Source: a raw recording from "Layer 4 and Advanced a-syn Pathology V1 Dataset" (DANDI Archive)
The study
Alpha-synuclein preformed fibrils, which seed Lewy-like aggregates, were injected into mouse primary visual cortex (V1), and neuronal calcium was imaged there in vivo months later. The files do not say whether this mouse got fibrils or was a control.

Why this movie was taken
It is one of many recordings collected to follow V1 activity, here in layer 4; it was not chosen for what it shows and may be uneventful. Live Scnn1a-Cre:GCaMP8s mouse 1155, 5 months after injection, two-photon imaging. GCaMP8s, targeted mainly to layer 4 excitatory neurons, brightens when they fire; it does not label aggregates. The run is labelled DG, read as drifting gratings; stimulus times are not stored. Left: fluorescence at fixed contrast. Right: same field, dF/F above each pixel's 30th percentile in this clip, 0% black to +102% white; fine speckle is noise, embossed edges are tissue motion. Raw frames 430-1029 of 1500 (10 Hz), 4 averaged per frame: 150 frames, 0.4 s apart, 0 to 59.6 s of the clip. Rigidly aligned (largest shift 3 px), smoothed, not bleaching-corrected. Scale not recorded; view may be rotated or mirrored.

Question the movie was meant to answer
Which labelled cells, if any, change in brightness during the run, when and where, and are any changes shared between cells?

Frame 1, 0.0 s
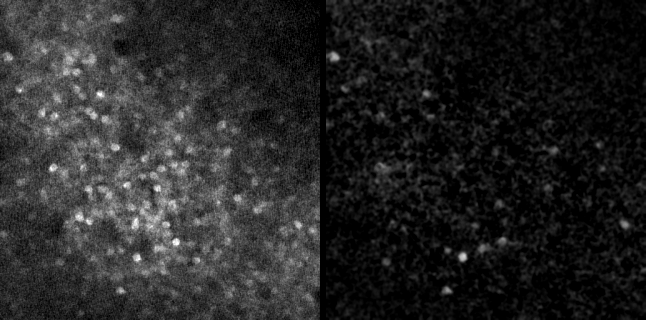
Layer 4 excitatory neurons of primary visual cortex are being imaged here, packed as small round somata in a haze of labelled processes and out-of-focus cells. From other work, these cells receive thalamic input carrying retinal signals, amplify it through recurrent excitation, and are held sparse by local inhibition, particularly from parvalbumin interneurons. Spikes open voltage-gated calcium channels; calcium binds GCaMP8s, which brightens quickly and fades over hundreds of milliseconds. Drifting gratings should therefore drive differently tuned cells at different moments. The wider study asks whether seeded alpha-synuclein disturbs this activity, but this mouse's treatment is unknown and aggregates are unlabelled.

The population begins in a sparse state: most somata sit near their own baseline, while a few are elevated. The strongest is in the lower part of the dense cluster, with weaker neighbours beside it, another cell just below the cluster and one at the far edge of the labelled band. Some neurons bright in raw fluorescence barely register in dF/F, so their brightness probably reflects indicator level or resting calcium more than current firing. The poorly labelled corner may lack expressing cells or lie at another depth. One frame cannot separate a rising response from a decaying one, or show whether the active cells share a drive.

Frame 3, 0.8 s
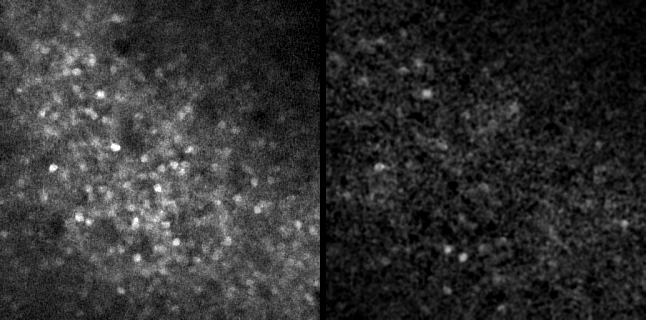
Activity is passing between individual layer 4 neurons rather than rising in one coordinated burst. The strongest cell in the lower cluster stays high through 0.4 s, then fades somewhat, while its immediate neighbour brightens by 0.8 s. Two other somata beside them, and the cell just below the cluster, decline. A cell in the upper cluster rises progressively, and another on the cluster's flank is clearer by the end. The sustained signal probably reflects repeated spiking, since GCaMP8s should fade noticeably within this interval after a brief burst. Neighbours moving in opposite directions argue against one shared drive and would fit different tuning or local inhibition.

By 0.8 s a faint dF/F rise also spreads between the somata. Neuropil activity could contribute, but several somata appear or disappear in raw fluorescence at the same moment and the weakly labelled corner lifts too, so a small focal shift is at least as likely and makes the late single-cell changes less certain.

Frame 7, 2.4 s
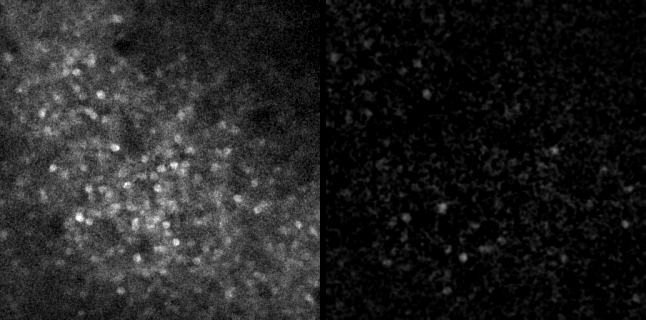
The active set of layer 4 neurons is turning over: cells that led at 0.8 s wind down while others take their place one at a time. The neighbouring pair in the lower cluster and the upper-cluster cell fade over more than a second, slower than GCaMP8s usually clears a brief burst, so their firing probably tapers rather than stops at once. The flank cell holds until 1.6 s, then drops out by 2.0 s. On the opposite side, a soma rises from 1.2 s, peaks around 1.6 s and declines by 2.4 s. One bright lower-cluster cell stays modestly raised from 1.6 s, and another near it appears only at 2.4 s.

These staggered time courses fit differently tuned cells or spontaneous firing better than a common burst, though stimulus timing is unknown. The diffuse signal sinks by 2.4 s even in the weakly labelled corner, so a focus or brightness change may contribute alongside falling neuropil activity.

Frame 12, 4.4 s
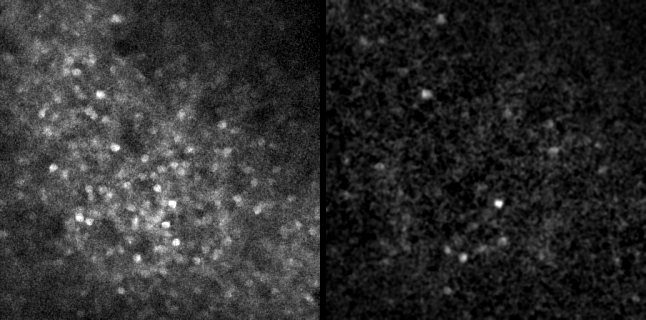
One lower-cluster neuron is now building a sustained response, absent at 2.4 s, emerging around 3.2 s and climbing to become the strongest dF/F signal by 4.4 s. GCaMP8s rises far faster than this, so the ramp probably reflects continued or accelerating spiking, with calcium entry outpacing clearance, rather than one brief burst. The soma also brightens in raw fluorescence while many neighbours do not, which favours real activity over a focal shift.

Other cells keep their own timing. A soma below it rises from 2.8 s, is strongest around 3.6-4.0 s and then weakens; a cell on the cluster's other side, raised at 2.4 s, fades by 3.6 s. The upper-cluster neuron fluctuates, dips at 4.0 s and jumps at 4.4 s, suggesting renewed firing. Two flank cells are raised together at 4.0 s, which could be shared input or coincidence.

The diffuse lift at 4.0-4.4 s again reaches the weakly labelled corner, so it cannot be read as neuropil activity alone.

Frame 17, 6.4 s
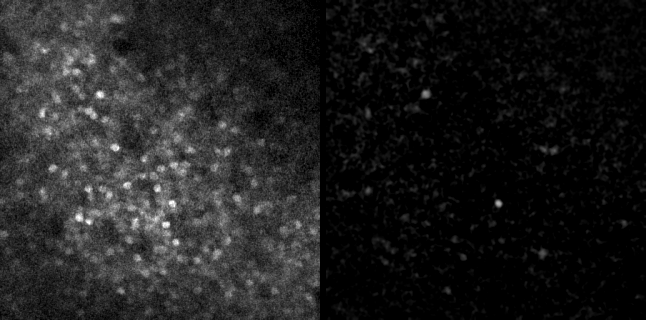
Two layer 4 neurons now hold long responses while most others begin to fall quiet. The dominant lower-cluster cell stays near its peak from 4.4 to 6.0 s and weakens at 6.4 s; the upper-cluster neuron stays raised through 5.6 s, then eases. GCaMP8s would have cleared a single burst well before this, so both probably keep spiking. Their overlap could reflect shared input, but they began rising at different times.

The flank activity raised at 4.0 s continues and gains a member. One of the two cells climbs to a peak near 5.2 s, while the other changes little to 5.2 s before fading. A soma touching the first appears at 4.8 s and is strongest at 5.2 s, so common local input is possible, although signal mixing between touching cells could also produce it. A diffuse patch near them is strongest at the same time, perhaps local neuropil activity. Meanwhile the soma at the lower cluster edge fades steadily, and a cell across from it emerges by 5.2-5.6 s and stays faintly raised.

At 6.4 s dF/F drops across the whole field, including the weakly labelled corner, so an overall dimming may exaggerate the final declines.

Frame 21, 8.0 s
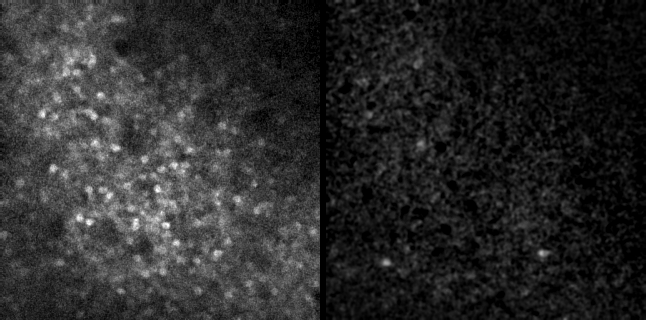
The opening set of layer 4 neurons winds down almost together, and the population passes through a quiet phase before a different set brightens. The dominant lower-cluster cell falls stepwise from 6.4 s and is lost in the background by 7.6 s; the upper-cluster neuron, the lower-edge soma and the flank cells fade over the same interval. Clearly raised somata drop from about fifteen near 5 s to about five by 7.2 s, even when each is compared with its own surroundings. Calcium clearance after spiking stops, or a short taper of firing, would explain this decline. Their similar endings could reflect lost shared drive, but nothing here identifies a stimulus offset.

By 8.0 s three separate somata stand out: one beyond the cluster's lower edge, already faint at 7.6 s; one on the opposite side that had been weakly raised at 6.4 s; and one between the upper and lower clusters. The diffuse signal lifts across the field, including the weakly labelled corner, while several somata appear as dark holes. The pattern of unresponsive cells and vessel shadows barely changes, so a focal shift is possible but not required. The holes show only that those cells sit below their clip baseline while their surroundings rise; inhibition is not a safe reading.

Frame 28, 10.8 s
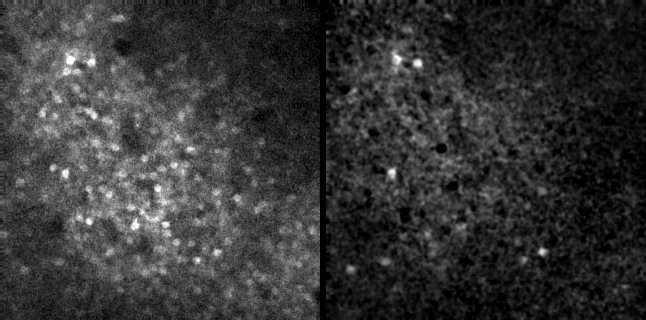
An upper-cluster layer 4 neuron now carries the main sustained response, and two other cells join late. It is faint at 8.4 s, clear at 8.8 s and strong from 9.2 to 10.8 s, so it probably fires repeatedly rather than in one brief burst. Its immediate neighbour and a more distant soma between the clusters then brighten abruptly together at 10.8 s, in raw fluorescence too. Shared input could recruit both, but this is a single coincidence.

Of the three cells that stood out at 8.0 s, the one between the clusters persists to 10.0 s then fades, one beyond the lower cluster peaks at 8.4 s and declines, and the one opposite stays raised. Their different endings weaken the idea of joint recruitment. A farther edge cell emerges by 9.2 s and strengthens.

The diffuse lift at 10.8 s is steepest around the upper cluster, by about 15% since 10.0 s, and weakest on the lower flank, which could reflect neuropil activity. The weakly labelled corner also brightens by about 11%, so this is a broad rise rather than one confined to the labelled band.

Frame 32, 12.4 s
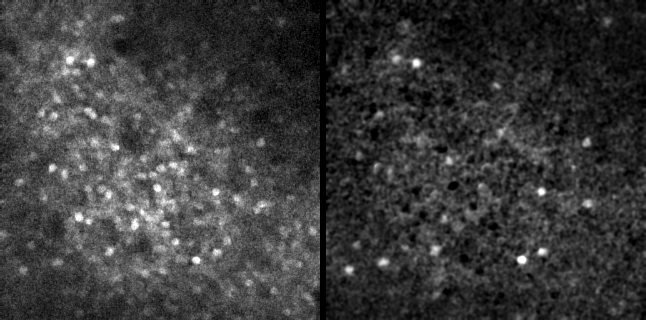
Layer 4 activity spreads from the upper cluster toward the lower cluster's edge and flank, where several neurons build up over about a second. Beyond the lower edge, a soma that was faint at 10.8 s climbs to one of the strongest responses by 12.0 s and stays high, beside a neighbour that was already active. A flank neuron follows nearly the same course, peaking around 12.0 s. Such gradual rises suggest continuing spikes, and the matched timing could reflect shared input or similar tuning.

The long-active upper neuron stays strong throughout, so its firing probably continues, while the neighbour that joined it at 10.8 s weakens by 12.4 s. The cell between the clusters that started with that neighbour is lost by 12.0 s. These two late recruits therefore both start together and fade within about half a second of each other, which fits a brief shared drive superimposed on the longer response, although a coincidence is not excluded.

Two weaker somata farther out on the flank emerge from 11.6 s. Several cells and fine processes sharpen on that side by 12.4 s, so a small focal shift may add to these later, weaker signals.

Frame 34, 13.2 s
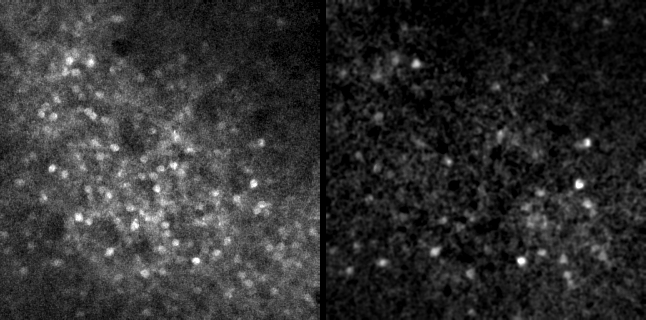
Layer 4 activity keeps turning over within the flank. The flank neuron that peaked near 12.0 s fades through 12.8 s and is weaker by 13.2 s, just as a soma farther out jumps from background to one of the strongest responses within one 0.4 s step, in raw fluorescence too. A weaker soma near the lower edge rises from background in the same step. So abrupt a rise suggests fresh bursts of spikes, and the pairing could reflect shared input or chance. The strongest cell beyond the lower edge stays high while its neighbour declines, so their overlap did not mean matched firing. A lower-cluster soma peaks at 12.8 s and then eases.

At 13.2 s a diffuse patch between these lower and flank cells stays bright while the signal falls elsewhere, including the weakly labelled corner. That contrast favours lingering local neuropil or out-of-focus cell activity over a global brightness change.

A branching process sharpens at 12.8 s and is mostly lost by 13.2 s; it could be dendritic calcium or a neurite passing through focus.

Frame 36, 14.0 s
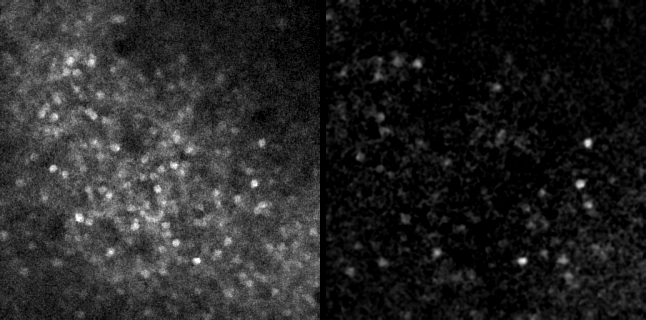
Layer 4 activity is thinning to a few persistent neurons. The soma that jumped abruptly at 13.2 s stays bright to 14.0 s, as do another flank cell and the strong cell beyond the lower edge, each dimming only modestly in dF/F. A single brief burst should have faded more by now, so the abrupt onset was probably followed by continued spiking. Their overlap could reflect similar tuning or shared recurrent input, but their earlier onsets were staggered.

The upper-cluster neuron holds through 13.6 s and then weakens clearly by 14.0 s, while its fainter neighbour changes little, so its firing is probably tapering. The lower-cluster-edge soma also winds down.

The diffuse patch between the lower and flank cells mostly fades by 13.6 s, sooner than the bright somata, so it does not simply follow them. By 14.0 s dF/F falls widely, including in the weakly labelled corner, so a focus or brightness change probably exaggerates the quietening, especially for faint cells.

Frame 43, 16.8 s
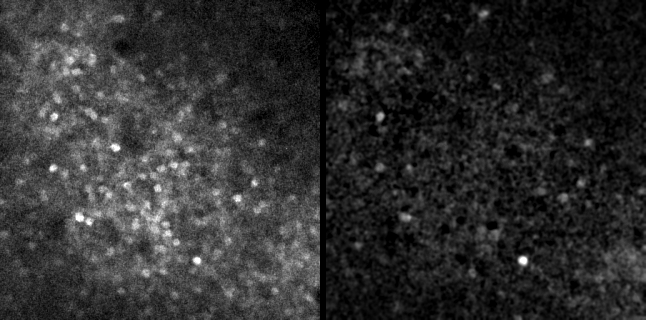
Layer 4 activity is handing over again: one neuron stays in play while its former companions wind down. The strong cell beyond the lower edge dips partly near 15.2 s, recovers by 16.0 s and is the dominant response at 16.8 s, in raw fluorescence too. Against its surroundings the dip is only about a quarter of its response, and the whole field is dim then, so its firing probably eased rather than stopped. Of the two flank cells it had overlapped with, one holds to 14.8 s, drops sharply at 15.2 s and is faint by 16.8 s; the other fades more gradually. The split argues against one lasting shared drive for all three.

A soma near the lower edge, already raised since 13.2 s, peaks at 14.4 s and is weak by 16.0 s, while a flank soma emerges by 16.0 s and stays modestly raised. On the opposite side, another soma strengthens by 16.8 s.

The diffuse signal falls to a minimum near 14.8-15.2 s and then lifts field-wide, including the weakly labelled corner, while dark somata appear. The pattern of unresponsive structure changes little, so a focal shift is possible but not needed, and the patch strongest beyond the lower flank could include neuropil activity.

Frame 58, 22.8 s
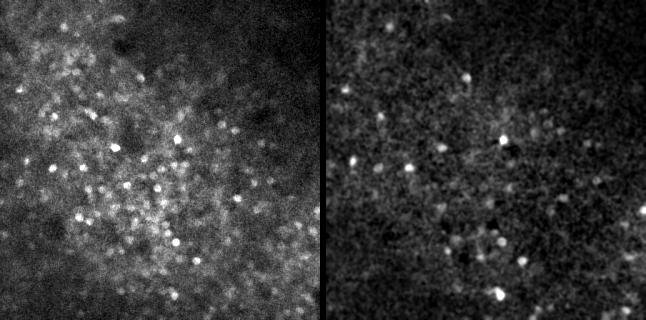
Layer 4 moves from a few active neurons to its broadest overlap so far. The cell beyond the lower edge stays strong through about 22.0 s and then eases, while a neighbour farther out emerges by 18.4 s and remains bright. Three somata, two between the clusters and one at the lower cluster's upper margin, go from faint at 18.8 s to strong by 20.0 s. They hold or strengthen at 20.8 s although the diffuse signal falls, so repeated spiking explains them better than a focal shift.

This near-joint rise could reflect shared visual or recurrent input, but the three soon diverge. One between the clusters peaks near 20.8 s and has weakened by 22.8 s; the other eases only modestly and the margin cell stays strong. An upper-cluster neuron peaks at 17.6 s, fades, then recovers most of its signal by 21.6-22.0 s, suggesting renewed firing. By 22.8 s more scattered somata join, including two near the upper cluster, so recruitment remains staggered.

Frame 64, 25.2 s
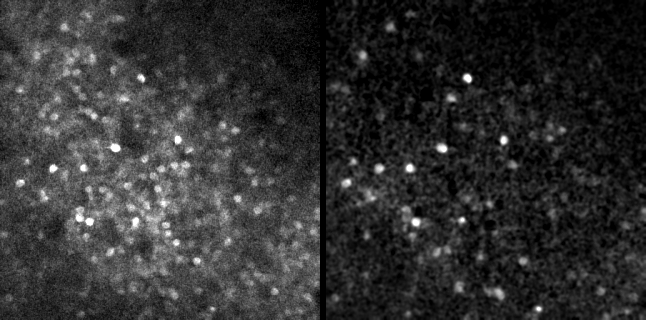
Layer 4 activity is shifting again: a few neurons keep firing while others are recruited in steps. Two strong somata at the middle of the field, active at 22.8 s, persist to 25.2 s, one easing slightly. An upper-cluster neuron and another between the clusters climb over 1-2 s to become equally prominent, suggesting continued or accelerating spiking. The cell beyond the lower edge winds down, and a far edge cell fades from 24.4 s.

Two lower-cluster somata and one at the lower margin brighten sharply around 24.0-24.4 s, the lower-cluster pair in raw fluorescence too. The brighter member of the pair and the margin cell already begin to rise at 24.0 s, and the partner follows one 0.4 s step later. The diffuse signal falls at 24.4 s, so a general brightness rise cannot explain them, and shared visual or recurrent input is possible. The brighter lower-cluster cell stays high to 25.2 s, probably by further spiking.

Two flank somata strengthen later, at 24.8-25.2 s, beside a diffuse patch that may be local neuropil. Recruitment thus remains staggered, with no population-wide burst.

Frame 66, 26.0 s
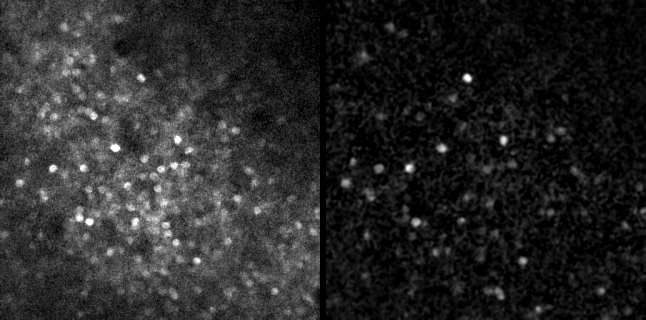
Layer 4 activity is contracting to a few persistent neurons, with no strong new recruitment. The upper-cluster neuron barely changes, and the somata between the clusters and at mid-field stay prominent although most dim, so they probably keep spiking. The lower-cluster pair that brightened together at 24.4 s now splits: the brighter cell declines but remains clear, while its partner is faint by 26.0 s. The lower-margin soma that joined them also drops sharply by 25.6 s. Their shared onset therefore did not become shared sustained firing; the quick fades fit GCaMP8s clearing calcium after a short burst.

The flank somata recruited last weaken too, along with the diffuse patch beside them, consistent with a brief local rise in neuropil activity. A cell beyond the lower cluster holds its modest signal, against the trend.

The dF/F background sinks across the field by 26.0 s, including the weakly labelled corner, so a focus or brightness change probably exaggerates the common dimming, but it cannot explain the unequal losses between cells.

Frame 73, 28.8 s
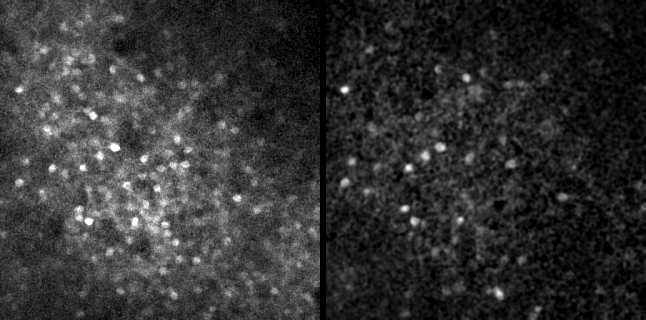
Layer 4 passes through a quiet spell, then a different set of neurons takes over. The mid-field soma fades steadily and is nearly lost by 28.8 s. The upper-cluster neuron holds to about 27.6 s before weakening, so its firing probably tapers last. At the far edge of the labelled band, a soma silent at 27.2 s is clear by 28.0 s and dominant at 28.4-28.8 s, in raw fluorescence too; it probably begins a fresh run of spikes.

Between the clusters, one fading soma recovers while an adjacent cell emerges from 28.4 s, joining a third that had merely weakened. A lower-cluster soma brightens alongside them, and its neighbour partly recovers. Shared visual or recurrent input could explain this grouping. However, the diffuse signal also rises from 28.4 s, reaching the weakly labelled corner, while dark somata appear and a diagonal process sharpens. A small focal shift could contribute to these later gains, although most unresponsive structure keeps its pattern; the far-edge onset precedes it and is more secure.

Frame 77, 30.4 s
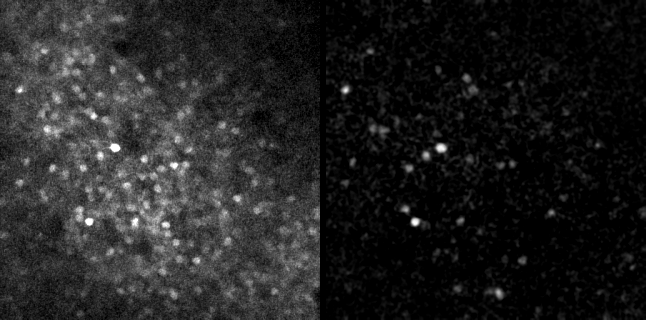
Layer 4 activity is narrowing onto two neurons that keep building while their neighbours fade. One soma between the clusters strengthens to a peak near 29.6-30.0 s, and a lower-cluster soma climbs more gradually to match it by 30.0 s. Both are bright in raw fluorescence and rise while the diffuse signal falls, which supports repeated spiking over the focal shift suspected at 28.8 s. Their similar ramps could reflect shared visual or recurrent input, though similar tuning or coincidence would look the same.

Their companions follow a different course. The other two cells between the clusters and the lower-cluster partner are strongest around 29.2 s, then decline, so the group did not share one sustained drive. The far-edge leader stays strong until 30.0 s before easing. A mid-field soma brightens modestly by 29.6-30.0 s.

At 30.4 s dF/F drops sharply everywhere, including the weakly labelled corner, so a focus or brightness change probably exaggerates the last losses.

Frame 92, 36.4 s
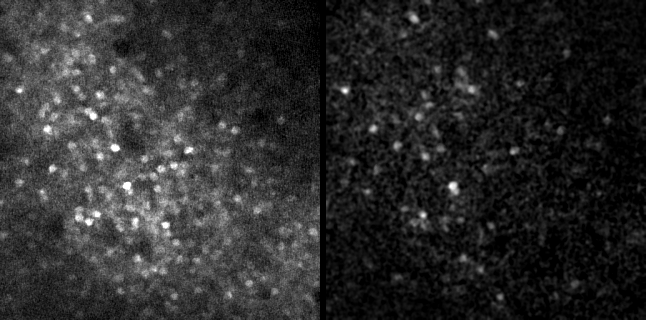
Layer 4 activity passes from the two neurons leading at 30.4 s to a staggered new set, while the far-edge neuron keeps responding throughout. The lower-cluster leader drops sharply by 31.2 s and is almost gone by 34.4 s; the one between the clusters declines more slowly. Both declines outlast GCaMP8s clearance, so firing probably tapers, and the split weakens the case for shared drive behind their earlier ramps. The far-edge neuron stays bright and strengthens again near 34.8 s, which suggests sustained spiking.

In the upper cluster, one soma flares to 32.8 s and drops by 33.6 s, while another fluctuates, so they do not follow one course. A lower-cluster cell peaks at 33.2-33.6 s, then fades. At mid-field two touching somata take over: the upper is raised by 33.2 s and holds, the lower joins from 34.8 s, and together they dominate from 35.6 s. At 34.8 s a cell at the field's far margin beyond the upper cluster jumps from faint to bright within 0.4 s, alongside a former companion between the clusters. Shared input is possible; the margin cell holds until 36.0 s and both are lower by 36.4 s, fitting a bout of about a second or two.

A diffuse patch beside the upper cluster at 32.4 and 35.2 s may be neuropil, but the late lift reaches the weakly labelled corner, so a general brightening may contribute.

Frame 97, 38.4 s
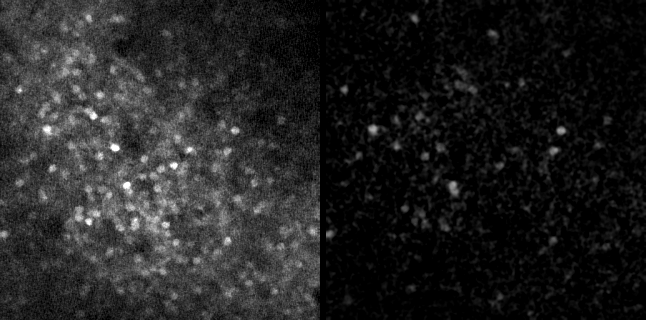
Layer 4 activity spreads from the mid-field pair to a flank pair, with little sign of a population-wide burst. At mid-field the lower of the touching somata climbs close to its partner by 36.8-37.6 s and then fades, while the upper one barely changes against its surroundings, so its firing probably continues. Their closeness makes some signal mixing likely, so shared firing is unproven.

On the flank, one faintly raised soma climbs to a first peak near 37.6 s and stays strong; a neighbour emerges at 37.2 s and also persists. Both brighten in raw fluorescence, and their overlap could reflect similar tuning or shared input, though the first starts earlier. Across the labelled band, another soma strengthens by 36.8 s and holds, suggesting continued spiking. The lower-cluster soma bright at 36.4 s drops within 0.4 s, fitting calcium clearance after a short burst.

The diffuse signal lifts at 37.2 s, then falls field-wide by 38.4 s, so a change in overall brightness may exaggerate the final dimming.

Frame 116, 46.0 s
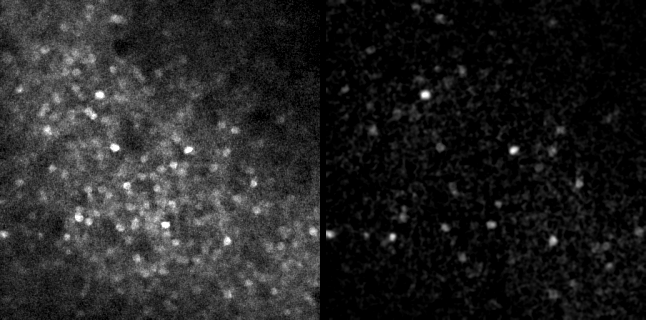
Layer 4 hands over from one set of neurons to another, and the new set shares an unusually close onset. The flank pair declines by 40.8 s, as does the lower of the touching mid-field cells; the upper one outlasts them and eases only after about 40.4 s. A soma between the clusters stays near its peak at 40.0-40.8 s, then weakens, probably as its firing tapers.

At 42.4 s dF/F collapses field-wide, including the weakly labelled corner, but the pattern of unresponsive structure is unchanged, so the field dims as a whole rather than refocusing. From 42.8 s, an upper-cluster neuron and another toward the flank rise, and by 43.6 s they are strikingly bright, in raw fluorescence too. Somata at the lower cluster's edge, lower flank and far edge of the band start within about the same 0.8 s. Roughly half of the cells raised near 41 s are gone afterwards, so recovery of overall brightness cannot explain this. Shared visual or recurrent input is plausible, and persistence to 46.0 s suggests repeated spiking.

A diffuse patch around the lower flank at 43.6-44.8 s largely spares the weakly labelled corner, fitting local neuropil activity. It subsides at 45.2 s and partly returns by 45.6-46.0 s while the brightest somata stay high, so it does not simply follow them.

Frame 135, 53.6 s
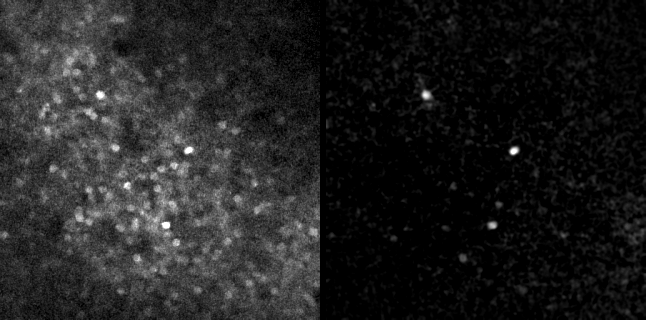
Layer 4 sheds most of the group recruited near 43.6 s, and activity narrows to a few strongly firing neurons. The lower-edge, lower-flank and far-edge somata fade at different rates, so their close onset did not become shared sustained firing. A flank soma jumps within 0.4 s at 46.8 s, stays high to about 48.0 s and then declines.

The field dims strongly at 47.2-48.0 s and again at 49.2 s, which makes cells look quieter than they are. Against its surroundings the mid-field neuron holds steady through this dimming and then strengthens slightly, so it probably keeps spiking. A lower-cluster neuron, weakly raised earlier and fading by 48.4 s, climbs to a dominant response by 49.6 s, in raw fluorescence too. The field stays dark around it, which argues against a brightness change. Shared visual or recurrent input with the mid-field cell is plausible, but by 53.6 s the lower cell weakens while its partner holds.

The upper-cluster neuron weakens partly at 48.4-49.6 s and recovers by 50.0 s, suggesting reduced then renewed firing; a nearby margin cell peaks during that lull. A few lower-cluster somata join weakly from 51.6-52.0 s. The faint late lift on the far lower flank could be neuropil or focus.

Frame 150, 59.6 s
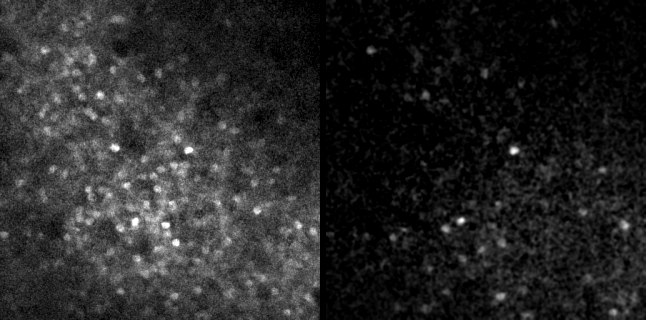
Layer 4 recruits a small group around its persistent responders, loses part of it, then shifts toward the lower flank as the clip ends. By 55.2-55.6 s two adjacent lower-cluster somata, a lower-margin cell and two somata around the upper cluster have brightened, from little or no signal at 54.4 s. The lower-margin cell peaks near 56.8 s while one upper soma is already fading, so any shared visual or recurrent input did not hold them together. The upper-cluster neuron and the earlier lower-cluster leader decline over several seconds, probably as firing tapers.

The mid-field neuron weakens gradually to 58.4 s, then recovers by 59.6 s. At 58.8 s one of the lower-cluster pair, another lower-cluster soma, a far-flank soma and one below the cluster brighten within a single 0.4 s step, which suggests fresh spiking. The surrounding diffuse signal climbs over the next 0.8 s, by about 16% on the lower flank since 58.4 s but only 4-6% in the upper cluster and weakly labelled corner. Cells and neuropil rising together in one region favour a local burst of network activity over a general brightness change, though local focal drift is not excluded.

Across the clip, activity remains sparse and rotating: small groups sometimes start together but rarely stay matched.

